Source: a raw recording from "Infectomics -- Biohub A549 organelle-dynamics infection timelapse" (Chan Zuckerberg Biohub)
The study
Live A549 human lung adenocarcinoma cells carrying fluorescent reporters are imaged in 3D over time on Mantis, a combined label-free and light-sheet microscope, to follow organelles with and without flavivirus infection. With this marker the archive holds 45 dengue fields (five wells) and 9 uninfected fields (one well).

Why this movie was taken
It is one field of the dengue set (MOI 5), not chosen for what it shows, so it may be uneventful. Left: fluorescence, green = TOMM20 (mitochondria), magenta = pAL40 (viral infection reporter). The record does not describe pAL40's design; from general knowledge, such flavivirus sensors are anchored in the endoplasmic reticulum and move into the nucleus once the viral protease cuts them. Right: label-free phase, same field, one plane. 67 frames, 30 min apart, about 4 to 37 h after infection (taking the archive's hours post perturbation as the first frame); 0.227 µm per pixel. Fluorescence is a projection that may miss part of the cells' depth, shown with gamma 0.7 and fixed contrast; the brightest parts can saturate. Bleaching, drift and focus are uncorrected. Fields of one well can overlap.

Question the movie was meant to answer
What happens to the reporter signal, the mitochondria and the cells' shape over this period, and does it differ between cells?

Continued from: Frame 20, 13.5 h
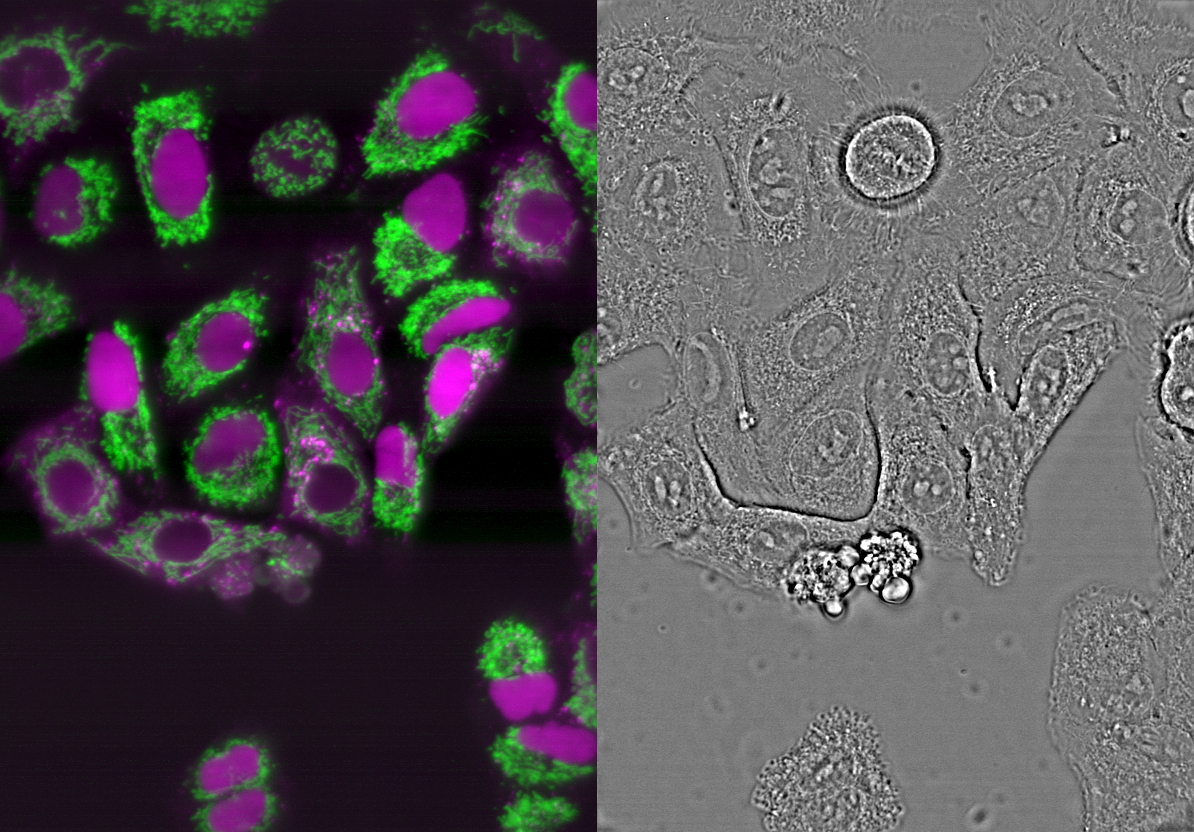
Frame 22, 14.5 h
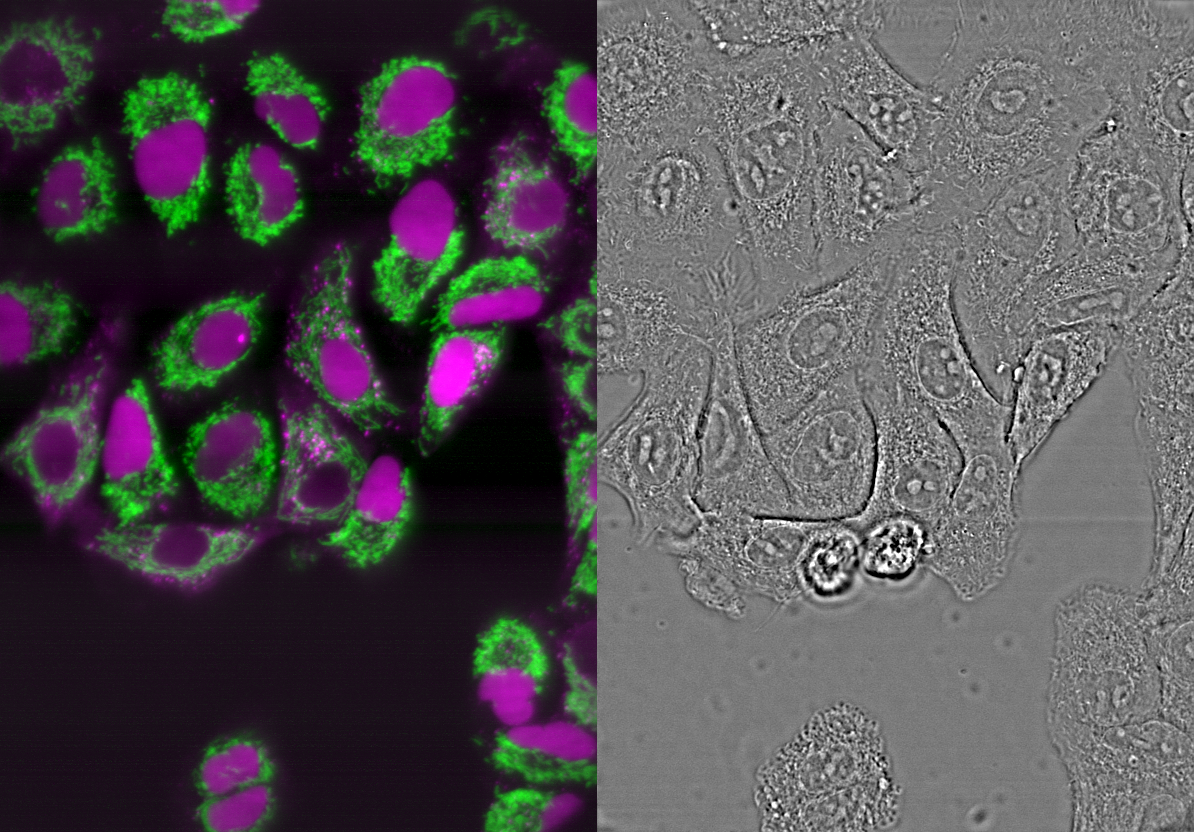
The large upper-centre cell finishes mitosis, so its rounding was division. By 14 h two daughters have flattened, with pAL40 already back in both nuclei. They refill only to a moderate level, as the mother's modest nucleus would predict if an existing pool is simply re-imported. A cell at the right edge, caught splitting at 13.5 h, gives the contrasting case: the upper of its two daughters rebuilds a mitochondrial ring around a nucleus that stays dark through 14.5 h, and its sister looks dim too. Division therefore does not by itself load a nucleus. The scattered mitochondrial pieces of the upper-centre pair crowd over the nuclei at 14 h, then form dense networks largely beside them by 14.5 h. This quick recovery supports mitotic fission rather than viral damage.

The two dead cells change from clusters of blebs into smoother, round bodies, the left one first, while their residual TOMM20 and pAL40 nearly vanish. They have probably lost membrane integrity and leaked or degraded their proteins (secondary necrosis), though lifting out of the imaged depth could also dim them.

The migrating cell pushes down between its neighbours, and the lower sister of the earlier division spreads along the free edge. The narrow cell keeps the brightest nucleus, its punctum-rich neighbours remain dimmer, and interphase mitochondria show no general fragmentation.

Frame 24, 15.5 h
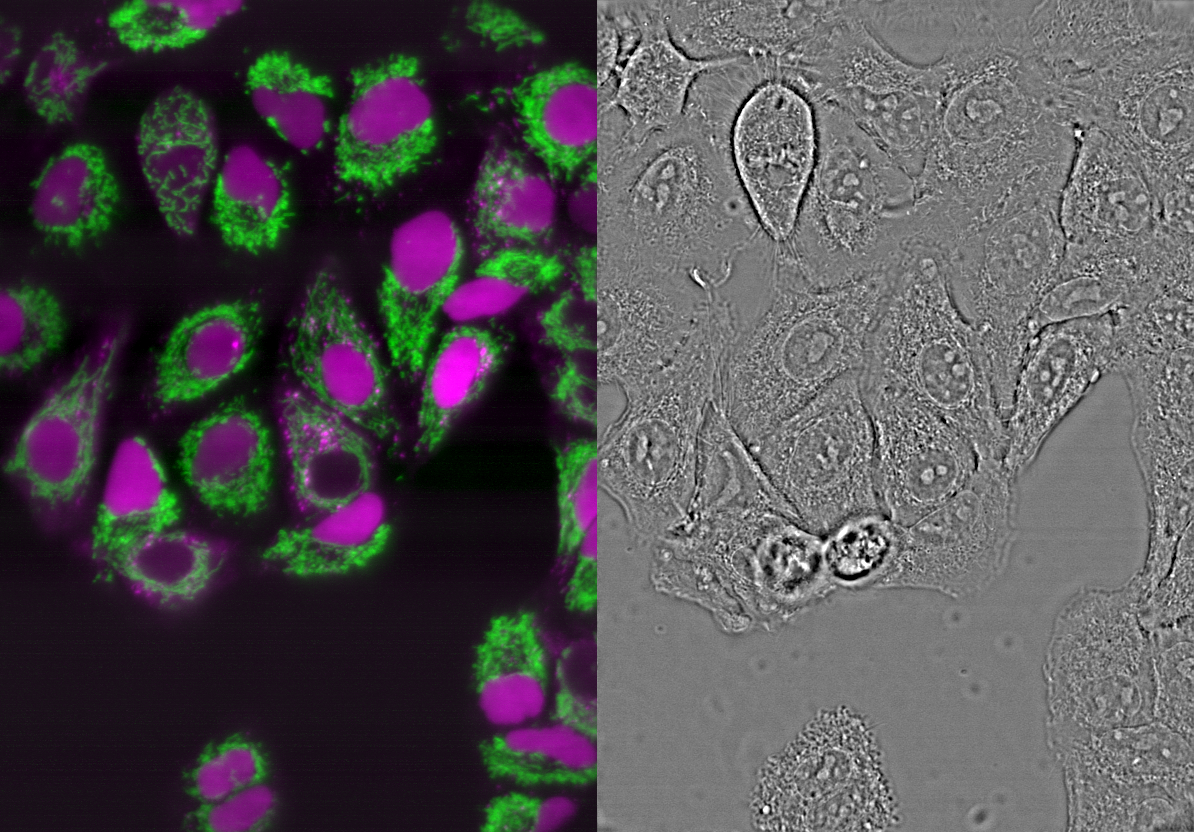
Two more cells enter or pass through mitosis, and they test how pAL40 fills nuclei. The bright-nucleus cell in the upper left of the island is still flat at 15 h. By 15.5 h it is a teardrop on retraction fibres, with a band across its middle in phase, probably a metaphase plate. Its nuclear pAL40 has dispersed, and TOMM20 marks well-separated, curved threads around a TOMM20-poor centre, so mitochondrial fission looks less complete than in the large upper-centre cell. The corner cell beside it had a dim nucleus. It is a sphere at 15 h and probably two respreading daughters by 15.5 h, with no bright nuclear refilling visible yet. This again suggests that mitosis redistributes an existing pool rather than creating one.

The left-edge spread cell's nucleus brightens modestly as its body narrows, so cleavage and thickness both remain possible. The narrow cell stays brightest, while a punctum-rich neighbour's nucleus remains dark. The dead pair shifts sideways together, probably carried by edge cells that keep spreading.

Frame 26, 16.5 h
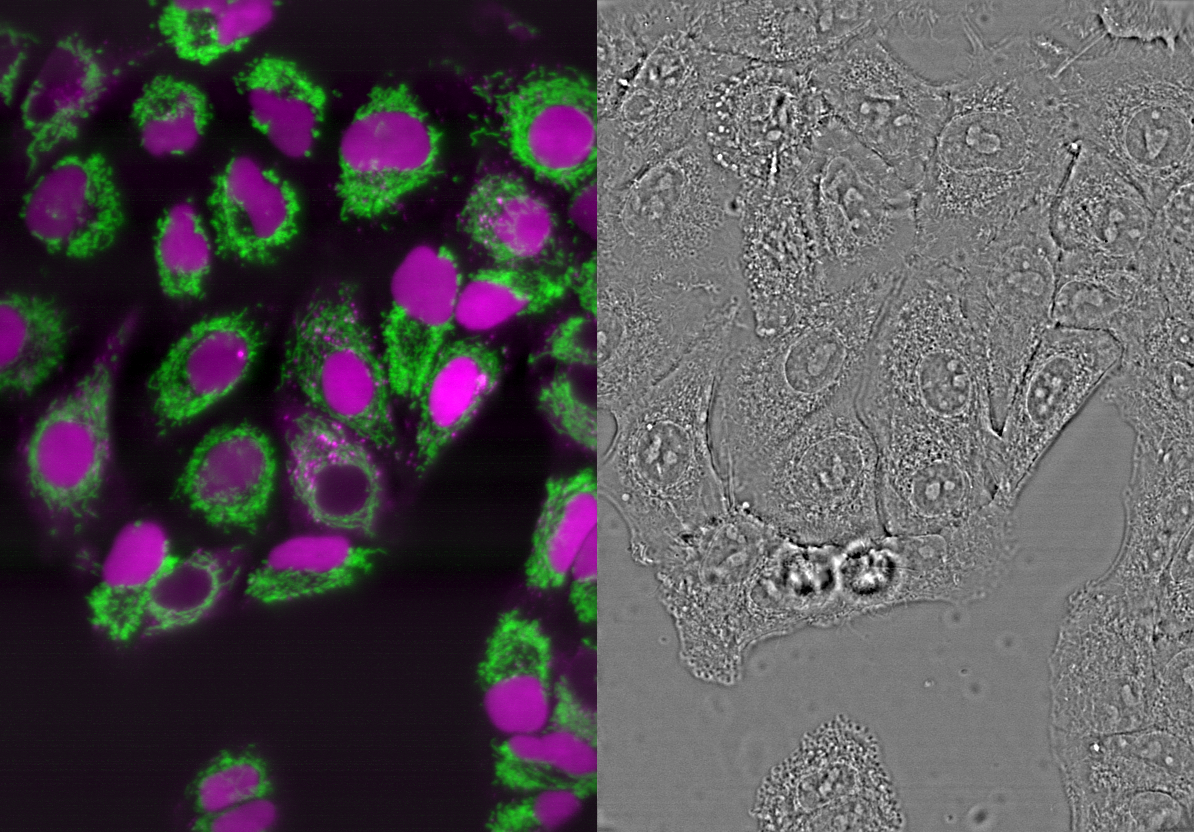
The upper-left teardrop cell completes division, which confirms that its mid-body band was a metaphase plate. By 16 h its two daughters have separated along the mother's long axis, perpendicular to the plate, as expected if the spindle lay along that axis. pAL40 is already returning to both small nuclei and strengthens by 16.5 h, while mitochondria form compact networks beside them. This again fits re-import of the mother's pool. The neighbouring corner cell respreads with threadlike mitochondria, but its visible nucleus remains fairly dim.

The left-edge cell's nucleus brightens further without mitosis and without obvious rounding, making new reporter release more plausible than thickness there. The punctum-rich cell with the dark nucleus still shows no nuclear pAL40, while its similarly punctate upper neighbour is clearly positive, so the divergence persists.

At the free lower edge, the left-hand cells push out a broad lobe, probably by actin-driven protrusion. The dead pair shifts with this moving margin. Interphase mitochondria still show no general fragmentation.

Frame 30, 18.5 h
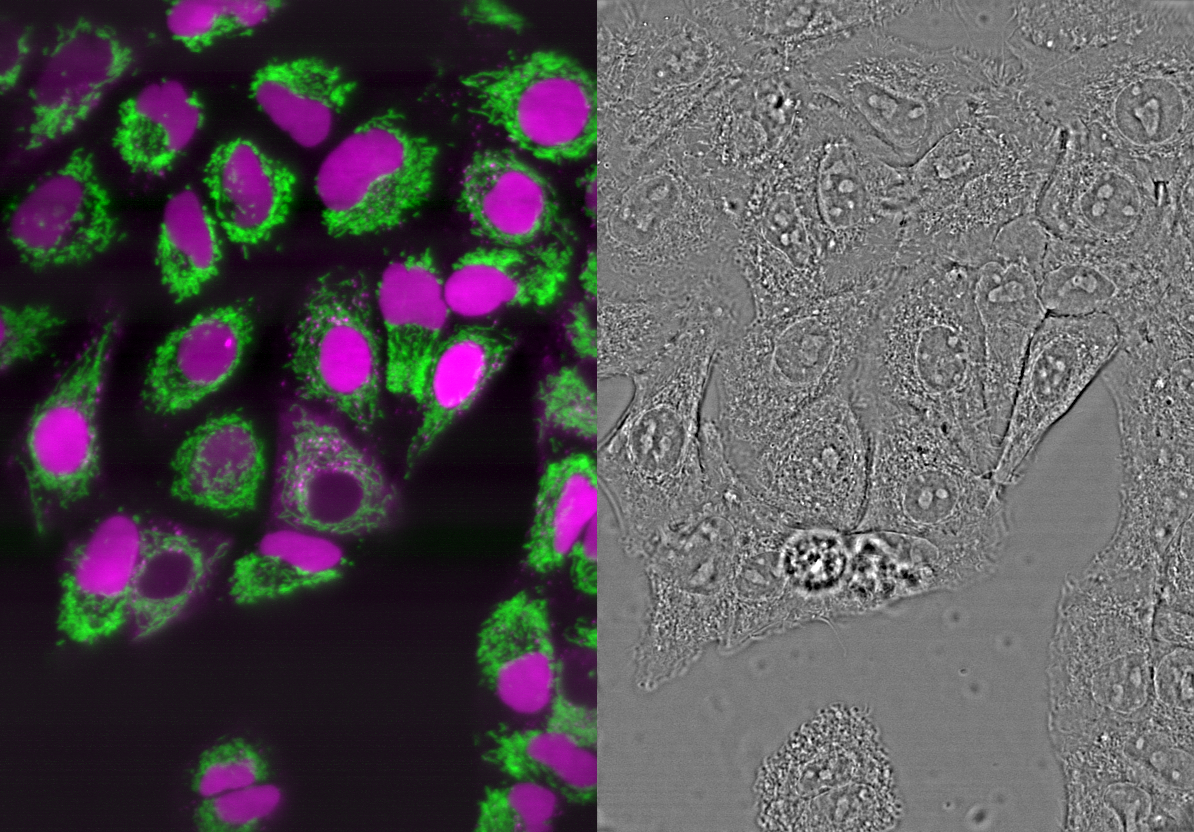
The clearest new candidate for reporter cleavage is the punctate cell at the island's upper right. Without dividing, its nucleus goes on filling with pAL40: the signal rises by about a third between 16.5 and 18.5 h, to roughly two and a half times its 13.5 h level, while the coarse puncta around and over it become less prominent. This gradual climb is what continuing protease activity would produce. The nucleus appears broader rather than narrower as it brightens, so thickness explains this poorly. Release from the ER would fit, although transfer from the puncta themselves is not shown.

The punctate cell with the dark nucleus is a useful contrast. Its puncta become finer and diffuse pAL40 outlines its cytoplasm, yet almost none enters the nucleus, as expected if its sensor is uncleaved. A second dark-nucleus cell at the free edge also persists beside a bright neighbour. The left-edge nucleus keeps brightening, but its cell narrows too.

The upper-left daughters finish spreading, and the edge lobe draws out leftward into a point. Mitochondria remain threadlike in bright- and dark-nucleus cells alike, so nuclear signal brings no visible fragmentation yet.

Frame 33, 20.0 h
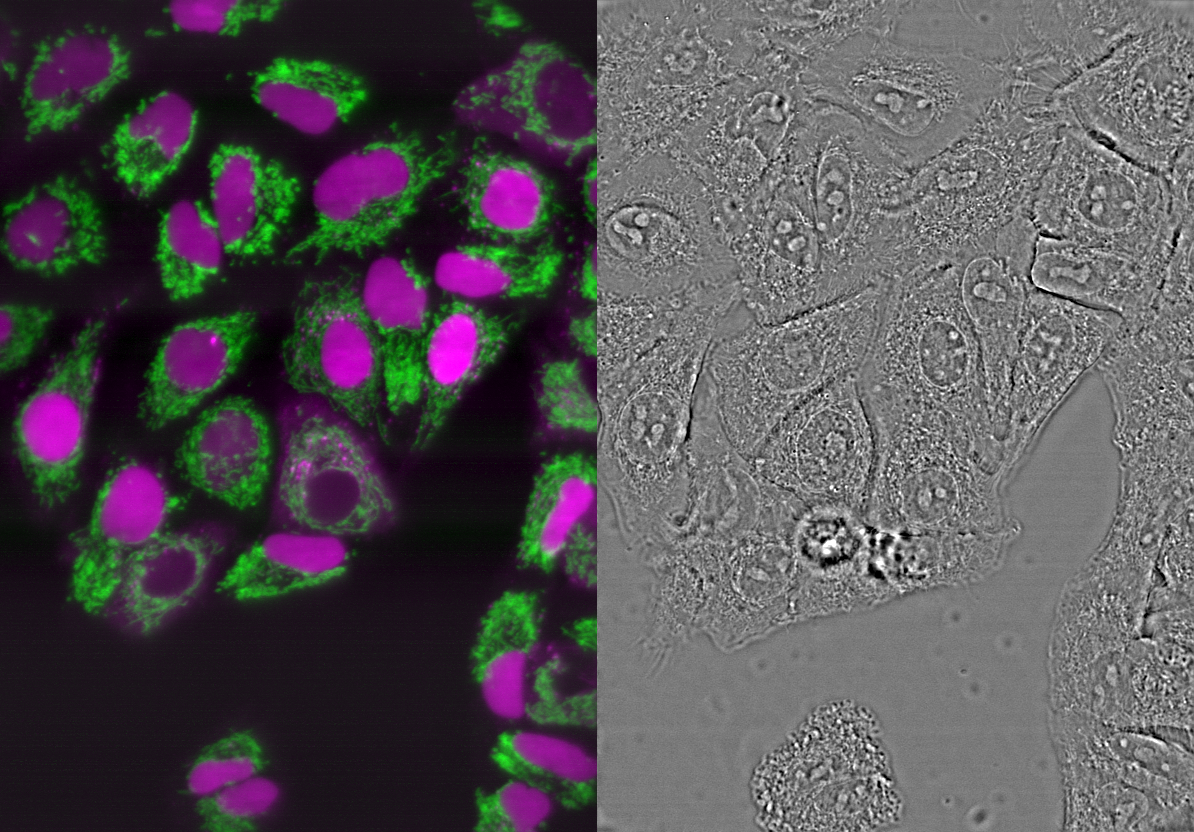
Reporter release, once strong, now looks stable rather than still spreading. The narrow cell supplies a useful test: its thick, sharply outlined edges flatten between 19.5 and 20 h, yet its nucleus remains the brightest. Thickness therefore explains little of that signal, and a persistent pool of nuclear pAL40, probably cleaved reporter, explains more. The punctate cell below keeps its dark nucleus and hazy cytoplasm, consistent with uncleaved sensor.

At the upper-right corner, a bright-nucleus cell probably enters mitosis. At 19.5 h its nucleus is smooth, with a clear nucleolus; at 20 h the same large oval is mottled and without nucleoli in phase, its pAL40 has spread through the cytoplasm, its mitochondria are thinner and its edges are pulling in. That is what chromosome condensation and nuclear envelope breakdown would do, and the nucleus itself has not moved away. Envelope rupture in a damaged cell is the alternative, which refilling daughters would exclude.

At the free edge, the pointed lobe retracts, leaving thin fibres, while that region's bright nucleus moves inward, leaving most mitochondria behind. The dead bodies shrink into granular remnants, probably breaking up. Mitochondria stay threadlike in most bright- and dark-nucleus cells.

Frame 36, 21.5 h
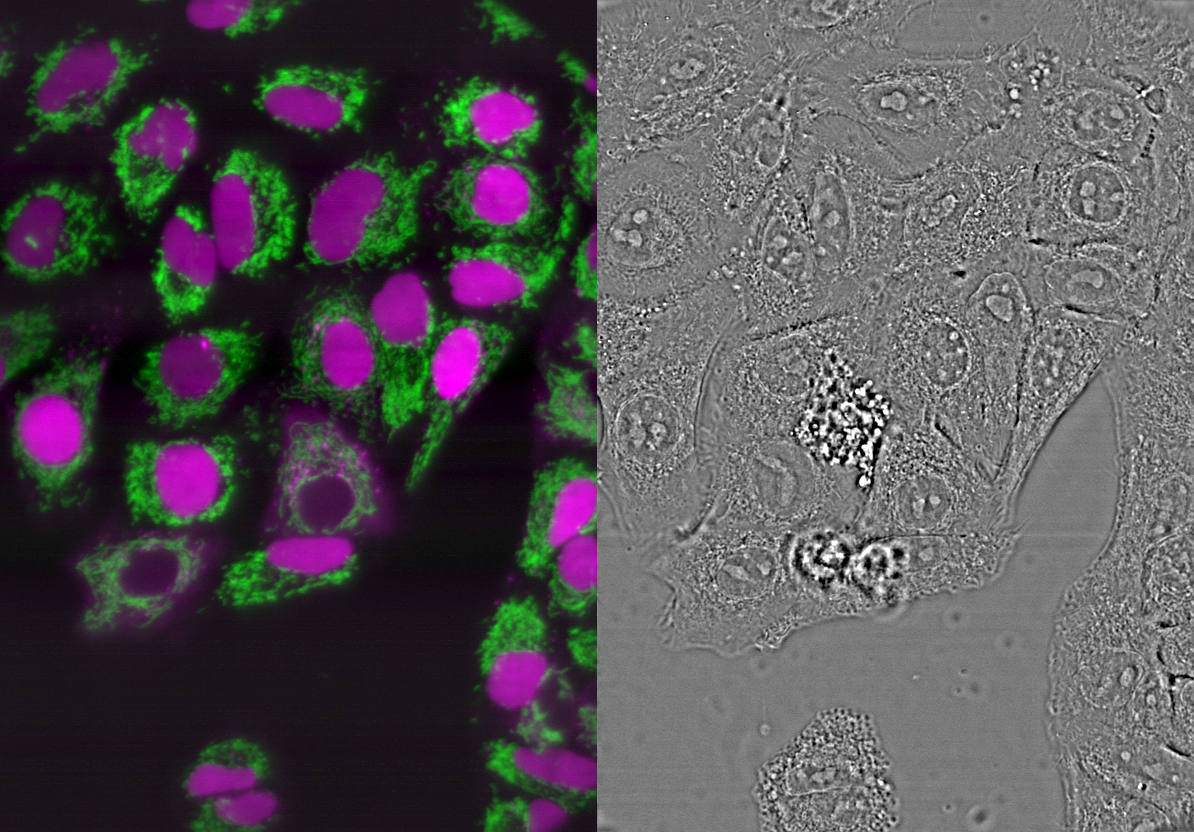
A third island cell dies, and it was not one of the strong reporter-positive ones. At 20 h it is intact, with abundant mitochondria and modest, mottled nuclear pAL40. By 20.5 h it is a cluster of blebs, and by 21 h only faint TOMM20 fragments remain. Apoptosis fits that speed, but the bright-nucleus cells beside it survive, so in this field strong pAL40 release does not predict death so far. A bright-nucleus neighbour moves into the vacated space by 21 h, and its nucleus stays bright as it rounds and broadens, which argues against thickness as the source of its signal.

The upper-right corner cell completes its division. At 20.5 h a furrowed pair is separating there, one daughter lying at the field edge, with pAL40 still diffuse in the cytoplasm but already gathering in a small nucleus. By 21 h that nucleus is at least as bright as its mother's was, and nucleoli are back. Refilling within an hour of envelope breakdown again fits re-import of the existing pool, concentrated into a smaller nucleus. No rounded metaphase was caught, so the cell passed through mitosis quickly or without rounding fully.

The two dark-nucleus cells remain dark, with threadlike mitochondria, and the narrow cell draws mitochondria into a lengthening tail along the free edge.

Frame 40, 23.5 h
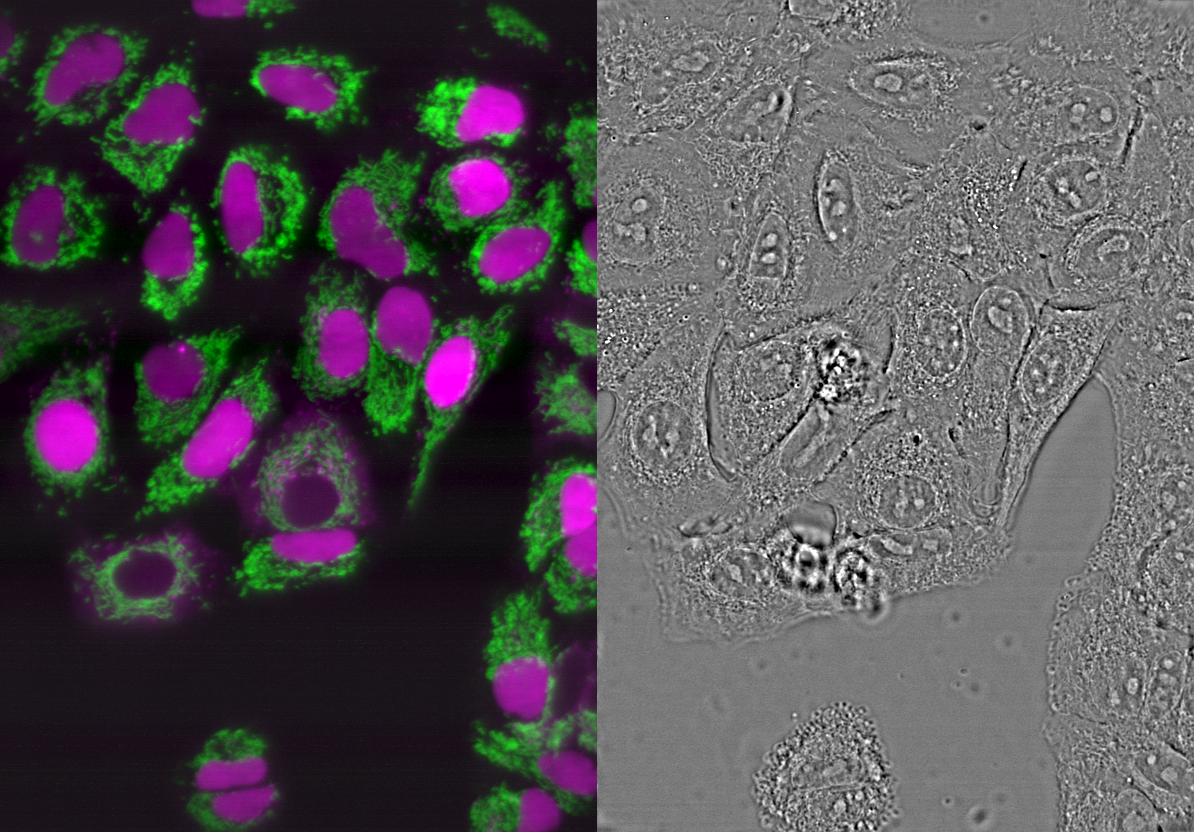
The island is closing over its latest casualty. The dead cell's bleb cluster shrinks sharply by 22 h and is a small granular remnant by 23.5 h. Fragments may be detaching or being engulfed by neighbours, as A549 cells can do, though no uptake is resolved here.

The bright-nucleus neighbour turns from broad to a spindle between 22 and 22.5 h and pushes toward the remnant, its mitochondria drawn out at both ends. Its nucleus elongates without brightening, so thickness again adds little to its pAL40. By 23 h a small gap opens behind it, above the older dead pair, probably as contacts there come under tension.

The large oval nucleus of the non-dividing upper-right cell bends into a lobed shape while mitochondria fill the space beside it, probably through cytoskeletal force. Its pAL40 is now fading, to little more than half its 18.5 h level by 23.5 h, whereas two other strongly positive nuclei hold theirs. Flattening of the nucleus could contribute, or the cell may no longer release enough reporter to replace what it loses. Other reporter states hold: the two dark nuclei stay dark within pAL40-positive cytoplasm, and most bright nuclei persist. Mitochondria remain threadlike in both groups, so reporter release still brings no general fragmentation.

